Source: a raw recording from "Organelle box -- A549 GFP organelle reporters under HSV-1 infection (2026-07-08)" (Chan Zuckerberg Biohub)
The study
Live A549 human lung adenocarcinoma cells, each well carrying one GFP-tagged organelle marker, are filmed uninfected or with mCherry-tagged herpes simplex virus 1 (HSV-1) at MOI 3, on an Andor Dragonfly spinning-disk confocal.

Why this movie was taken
It is one uninfected control field (well A3) of 18 control and 32 infected fields with this marker, made for comparison; it was not chosen for what it shows. Four panels show the same field. Top left: GFP-TOMM70, mitochondrial outer membrane, a maximum projection that may not span the cells' whole depth. Top right: label-free phase, one plane. Bottom left: the virus's mCherry channel, one plane; no virus was added here. Bottom right: Hoechst (DNA), one plane. There are 7 frames, at 0, 3, 6, 9, 12, 15 and 18 h after virus was added to the infected wells; 0.351 µm per pixel. Cells can move, divide or detach unseen between frames. Fluorescence is shown with gamma 0.7 and fixed contrast; the brightest parts can saturate. Bleaching, drift and focus are uncorrected. Fields of one well may overlap and are not independent replicates.

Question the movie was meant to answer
Without virus, what do the mitochondria, nuclei, cell shape and cell number do over 18 h, and what signal appears in the mCherry channel?

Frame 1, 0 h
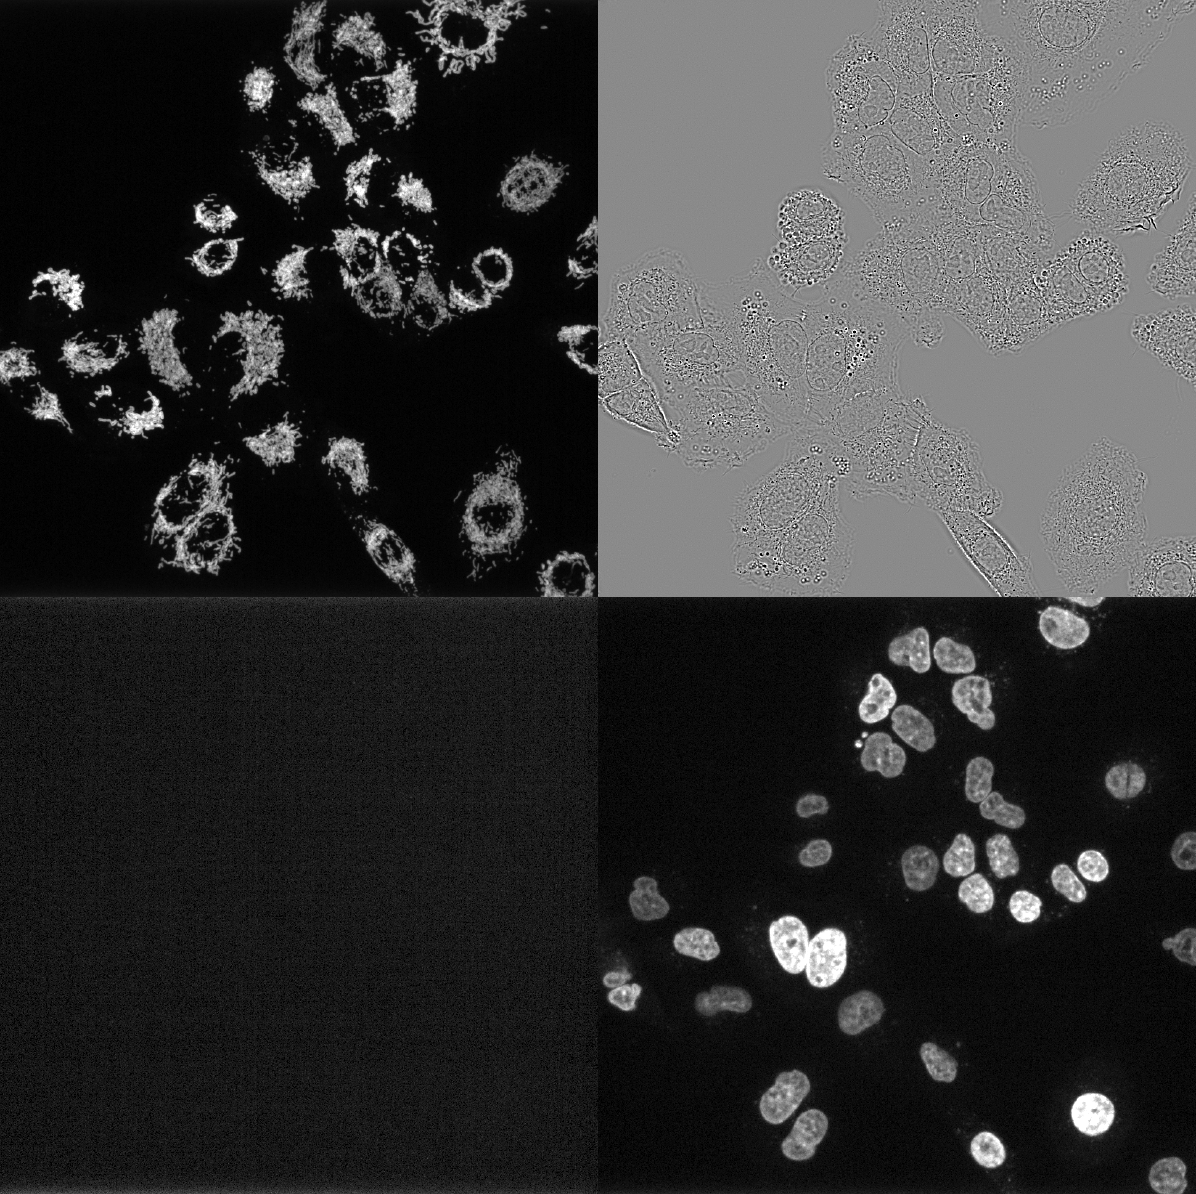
These A549 cells, an epithelial line from a lung adenocarcinoma, are growing as spread islands with free substrate around them, and the field holds about 35 nuclei. GFP-TOMM70 sits in the mitochondrial outer membrane, where TOMM70 serves as a receptor for imported proteins, so it outlines the organelle's shape but does not report membrane potential or respiration. Mitochondria continually fuse, divide and travel along microtubules, and that balance sets the network's form. In other work HSV-1 alters mitochondria and nuclei as it replicates; this uninfected field shows what growth, division and repeated imaging do alone.

At the start the cells look healthy and mostly in interphase. Their mitochondria are short rods and tubules packed near the nucleus, ringing it in some cells and banked to one side as a crescent in many, probably around the microtubule-organizing centre. Nuclei have smooth edges and textured chromatin; several are lobed, common in this aneuploid line, and Hoechst brightness varies with DNA content, dye uptake and focal plane. Two compact, adjoining cells with small nuclei, roughly half the typical area, may be recent daughters; rounded beads stud their margins outside the mitochondria, probably membrane blebs. Refractile droplets or vacuoles crowd some other cytoplasms. A few tiny Hoechst-bright bodies beside one nucleus could be micronuclei or apoptotic fragments. The mCherry channel holds only background noise, as expected without virus.

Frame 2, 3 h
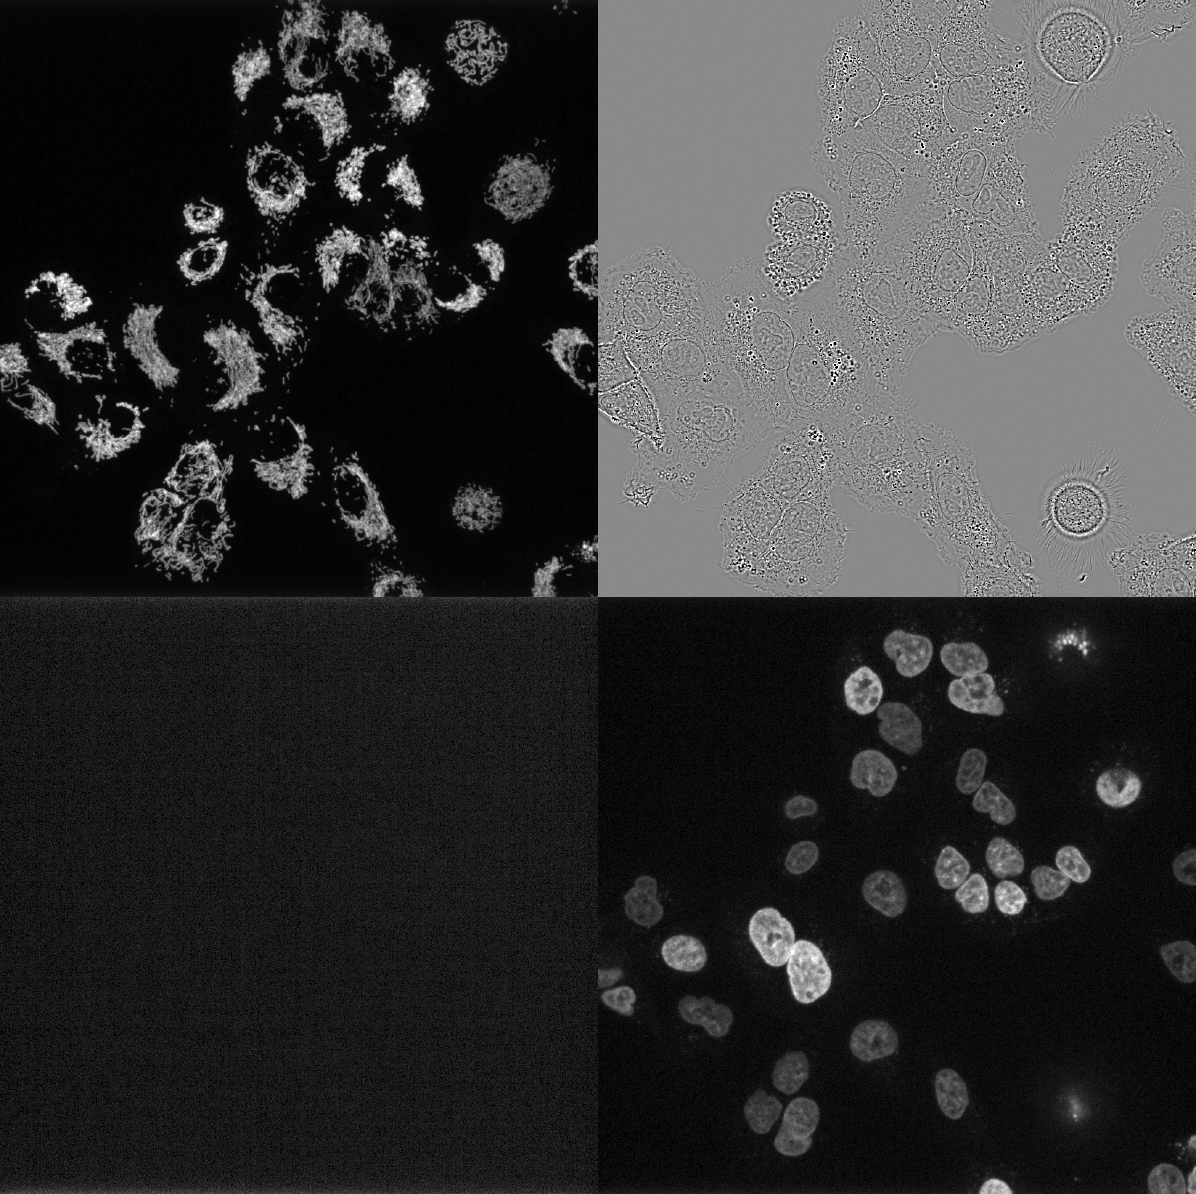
The population is cycling: two isolated, spread cells have rounded up, probably for mitosis. Each is now a smooth sphere ringed by fine retraction fibres, which keep a rounding cell anchored. Their mitochondria have left the perinuclear network and spread through the cell as separate, curved tubules, which helps both daughters inherit them. In place of an interphase nucleus, the Hoechst plane shows bright clumps in one and a faint streak in the other, as expected if condensed chromosomes now lie largely out of focus. Early death is possible, but the smooth outlines and intact tubules argue against it.

In the lower cluster, two nuclei have become three: the lobed one persists beside two smaller, dimmer nuclei, so its neighbour probably divided between frames. Elsewhere mitochondria reshuffle, with longer tubules in that cluster and some crescents opening around nuclei. The tiny Hoechst bodies are no longer visible, leaving their identity unresolved. mCherry stays at background.

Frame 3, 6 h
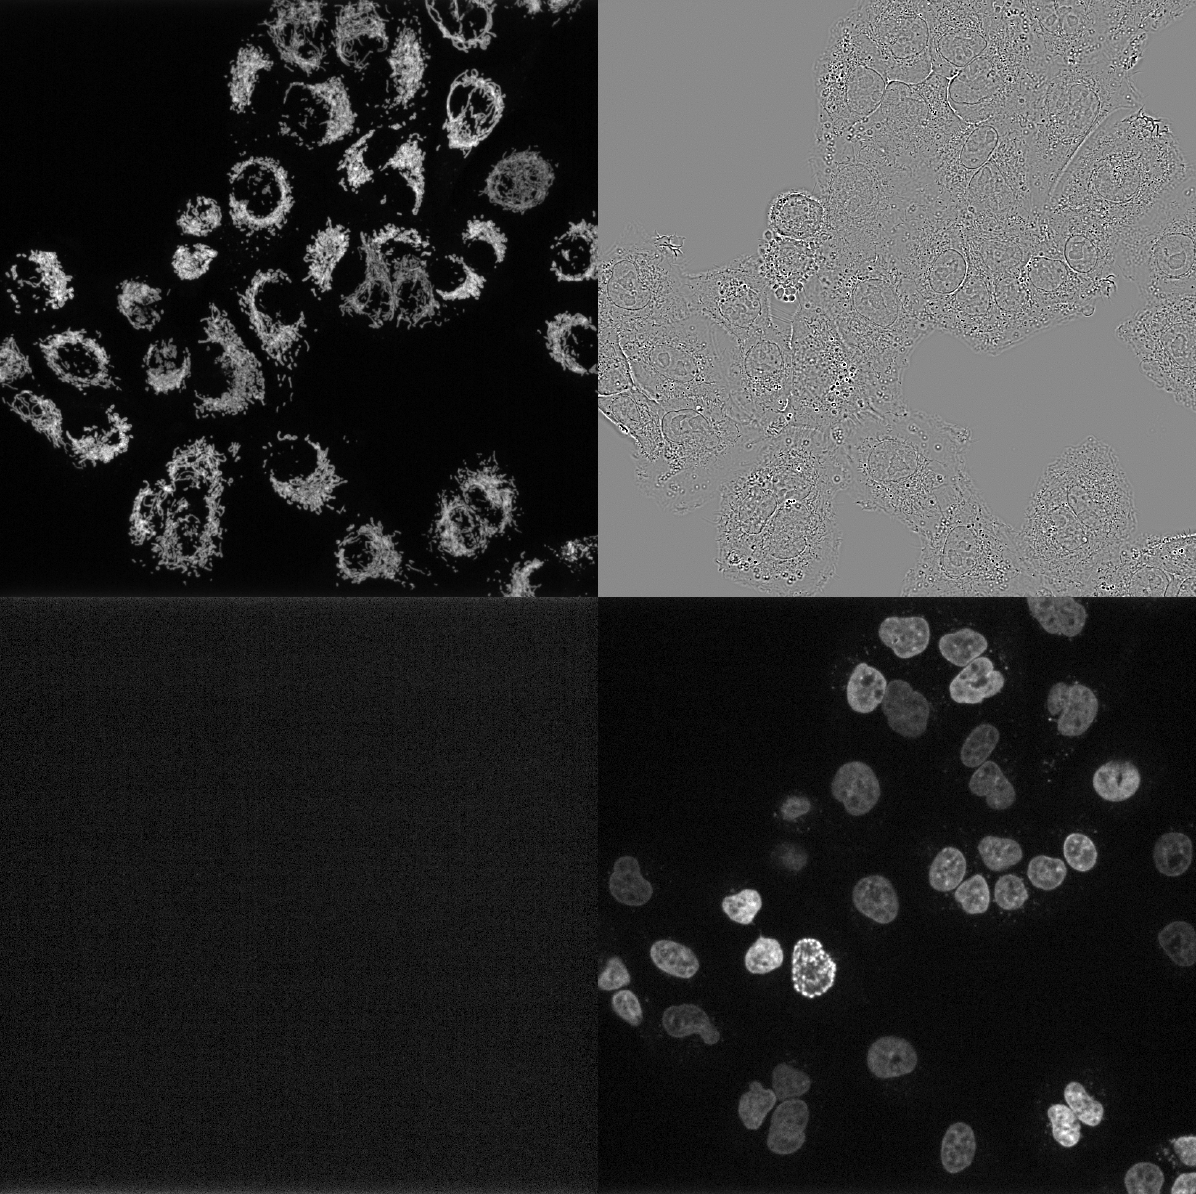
The field now shows cells at several stages of the division cycle. The lower rounded cell has become two spread, adjoining cells with paired nuclei, so it completed mitosis. The upper one probably did too: two nuclei ringed by long mitochondrial tubules now flank its former position. Both outcomes favour mitosis over early death. Each daughter has regathered its inherited mitochondria around its nucleus.

Of the two large, bright nuclei side by side, one has been replaced by two smaller ones, each with its own mitochondrial cluster, so that cell probably divided between frames. Its neighbour's chromatin has condensed into bright clumps within an intact nuclear outline, as in prophase. That cell's mitochondria remain a crescent, though looser, which suggests full dispersal comes later, with rounding.

The two compact cells have nuclei that are blurred and cut to smaller profiles, the lower one's area roughly halved, with mitochondria over them, probably because they have risen from the substrate; whether they are healthy is unclear. In the lower cluster, tubules look shorter again. About 40 nuclei are now present, and mCherry stays at background.

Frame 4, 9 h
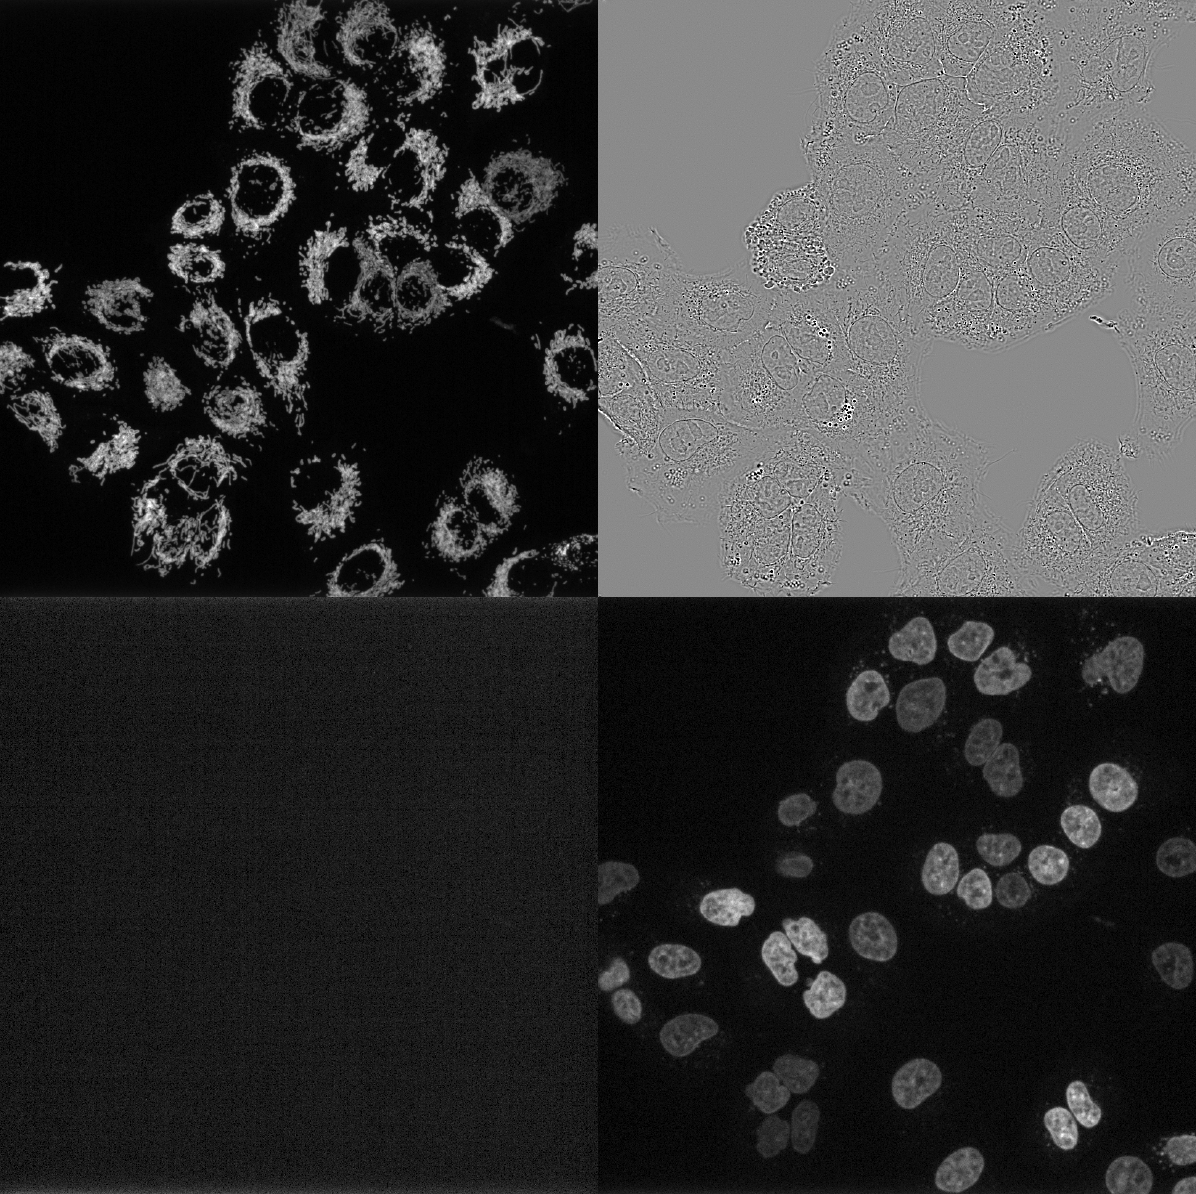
Division continues and its products are re-forming interphase cells. The prophase cell has completed mitosis unseen between frames: two textured nuclei now stand in its place beside the persisting neighbour, and its mitochondrial crescent has become two separate clusters, one around each new nucleus. In the lower cluster, two smaller, dimmer nuclei replace the large lower one, with a cell boundary apparently between them in phase, so that cell probably divided too. Its mitochondria include long, curved tubules, perhaps because fusion is rebuilding the network after mitotic fission, although the neighbouring cell shares this form.

The two compact cells have flattened again. Their nuclei are sharper and broader and mitochondria ring them instead of lying over them, which argues against death at 6 h. Rounded beads still stud their margins, outside the mitochondria, and are more likely membrane blebs than cytoplasmic droplets; blebs also occur in healthy cells while they spread or divide [PMC6391022].

About 41 nuclei remain in view; one at the upper edge is no longer visible, probably because its cell moved out, partly offsetting the births. mCherry stays at background.

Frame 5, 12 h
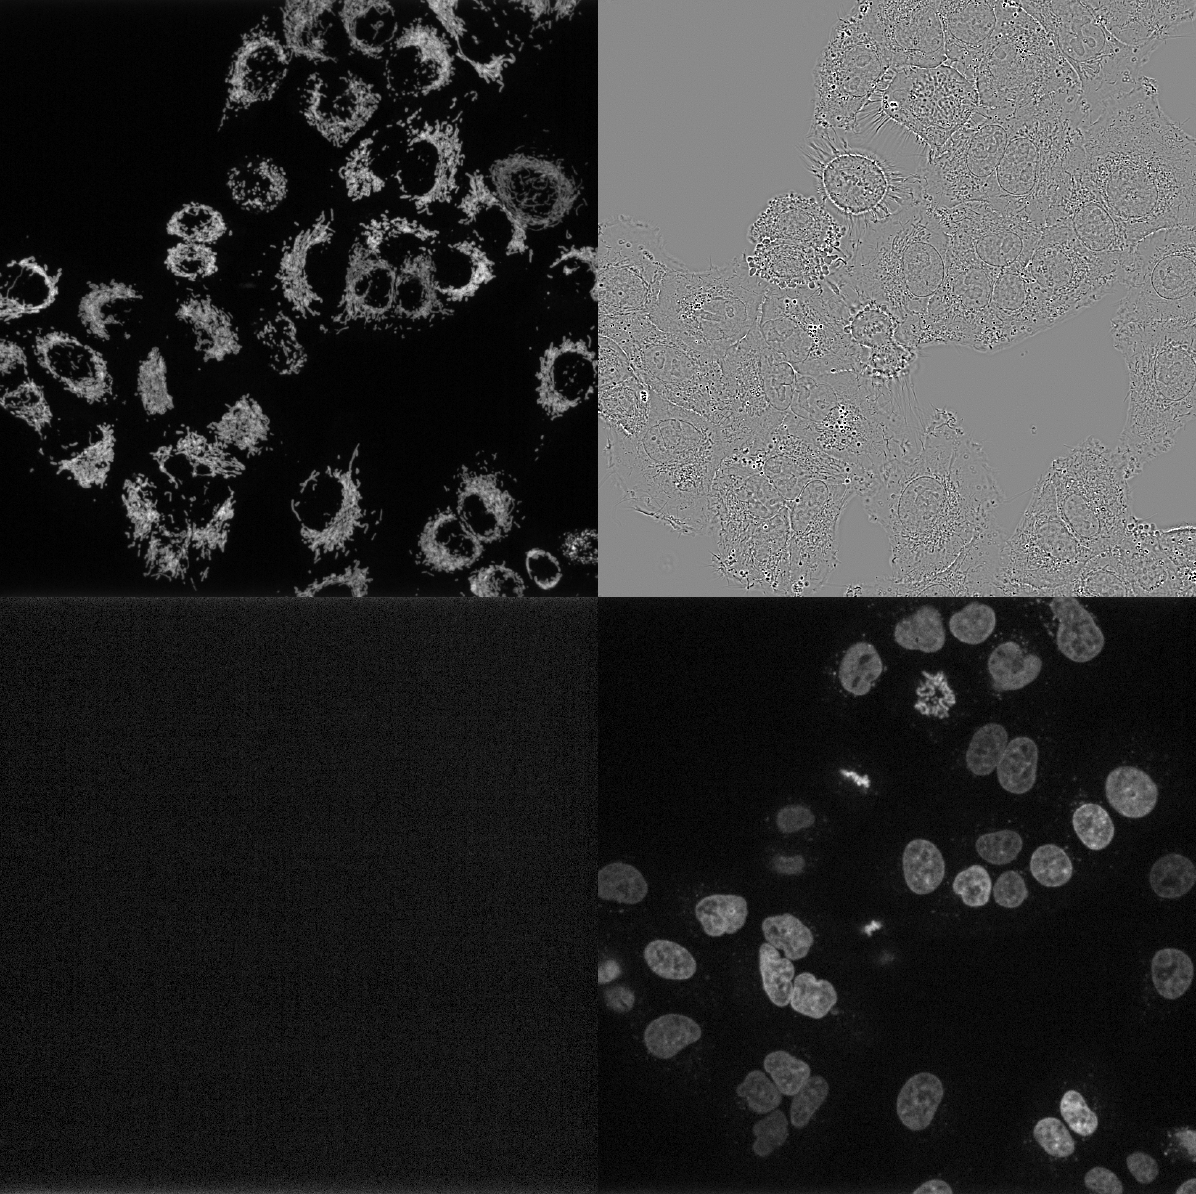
Mitosis is now caught at three stages at once, showing how these cells share out chromosomes and mitochondria. In the upper island, one cell has resolved its chromatin into a rosette of separate chromosomes, as in prometaphase, and is pulling in its margin while its mitochondria still pack densely around it. Nearby, a cell spread at 9 h is a sphere on retraction fibres; its narrow chromatin bar is a metaphase plate seen edge-on, and its perinuclear ring has become scattered short fragments. Further down, a pinched cell with one sharp and one faint chromatin mass is probably in late anaphase or telophase, with separate tubules in both halves and beaded, probably blebbing, margins.

The three support the 6 h idea that full dispersal accompanies rounding. In other cells, CDK1-cyclin B drives mitotic fission by phosphorylating DRP1, easing equal inheritance [PMC8595210].

A fourth cell, in the lower corner of the field, probably divided unseen: two nuclei of about half the area replace its single large one, each with its own mitochondria.

The two compact cells' nuclei have blurred again, so their flattening was not lasting. Nuclear number has risen only slightly, and mCherry stays at background.

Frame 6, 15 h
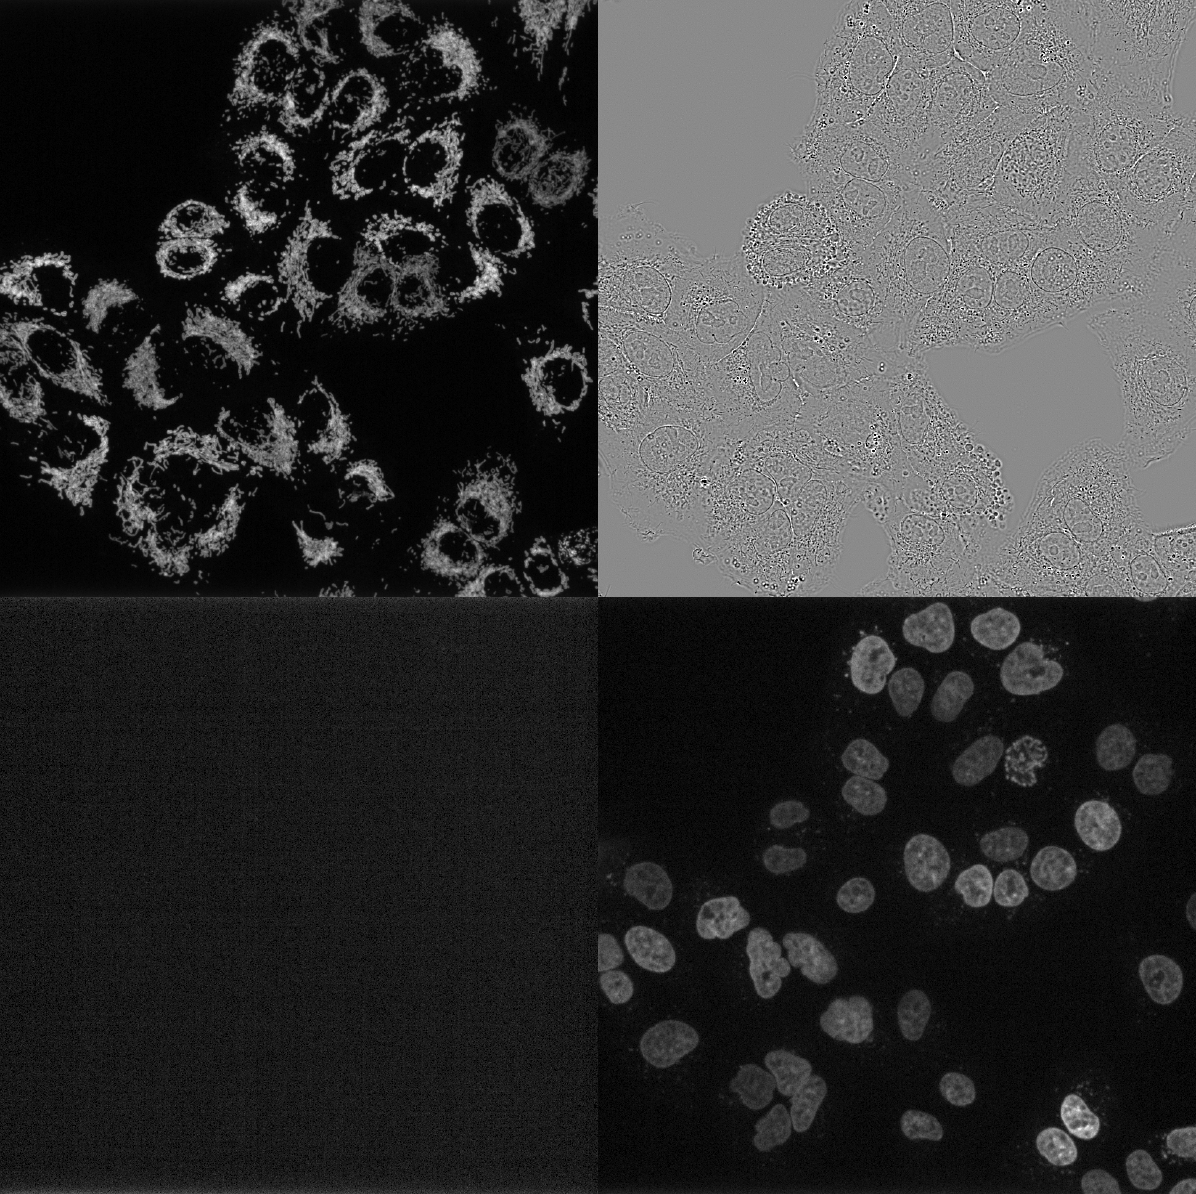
Chromosome segregation has succeeded in all the mitoses caught at 12 h, and their products are back in interphase. The rosette cell and the metaphase sphere have each given two smooth nuclei with mitochondria regathered beside or around them. The pinched cell probably became two well-separated cells, confirming cytokinesis if that match is right.

Two more large cells have been replaced by pairs, having divided unseen. One expressed little GFP-TOMM70, and both likely daughters are equally dim, as expected if they share its mitochondria. The other pair, in the lower part of the field, has compact mitochondrial clusters and beaded margins, perhaps blebbing during respreading.

A nucleus in the upper island has condensed into beaded threads, as in prophase, while its mitochondria still ring it, again placing condensation before dispersal. The two compact cells have begun to settle again: their nuclei have regained sharp outlines within the mitochondrial rings, while beads like those of the new daughters still line their margins.

About 45 nuclei are visible, with births partly offset by losses at the field edges. mCherry stays at background.

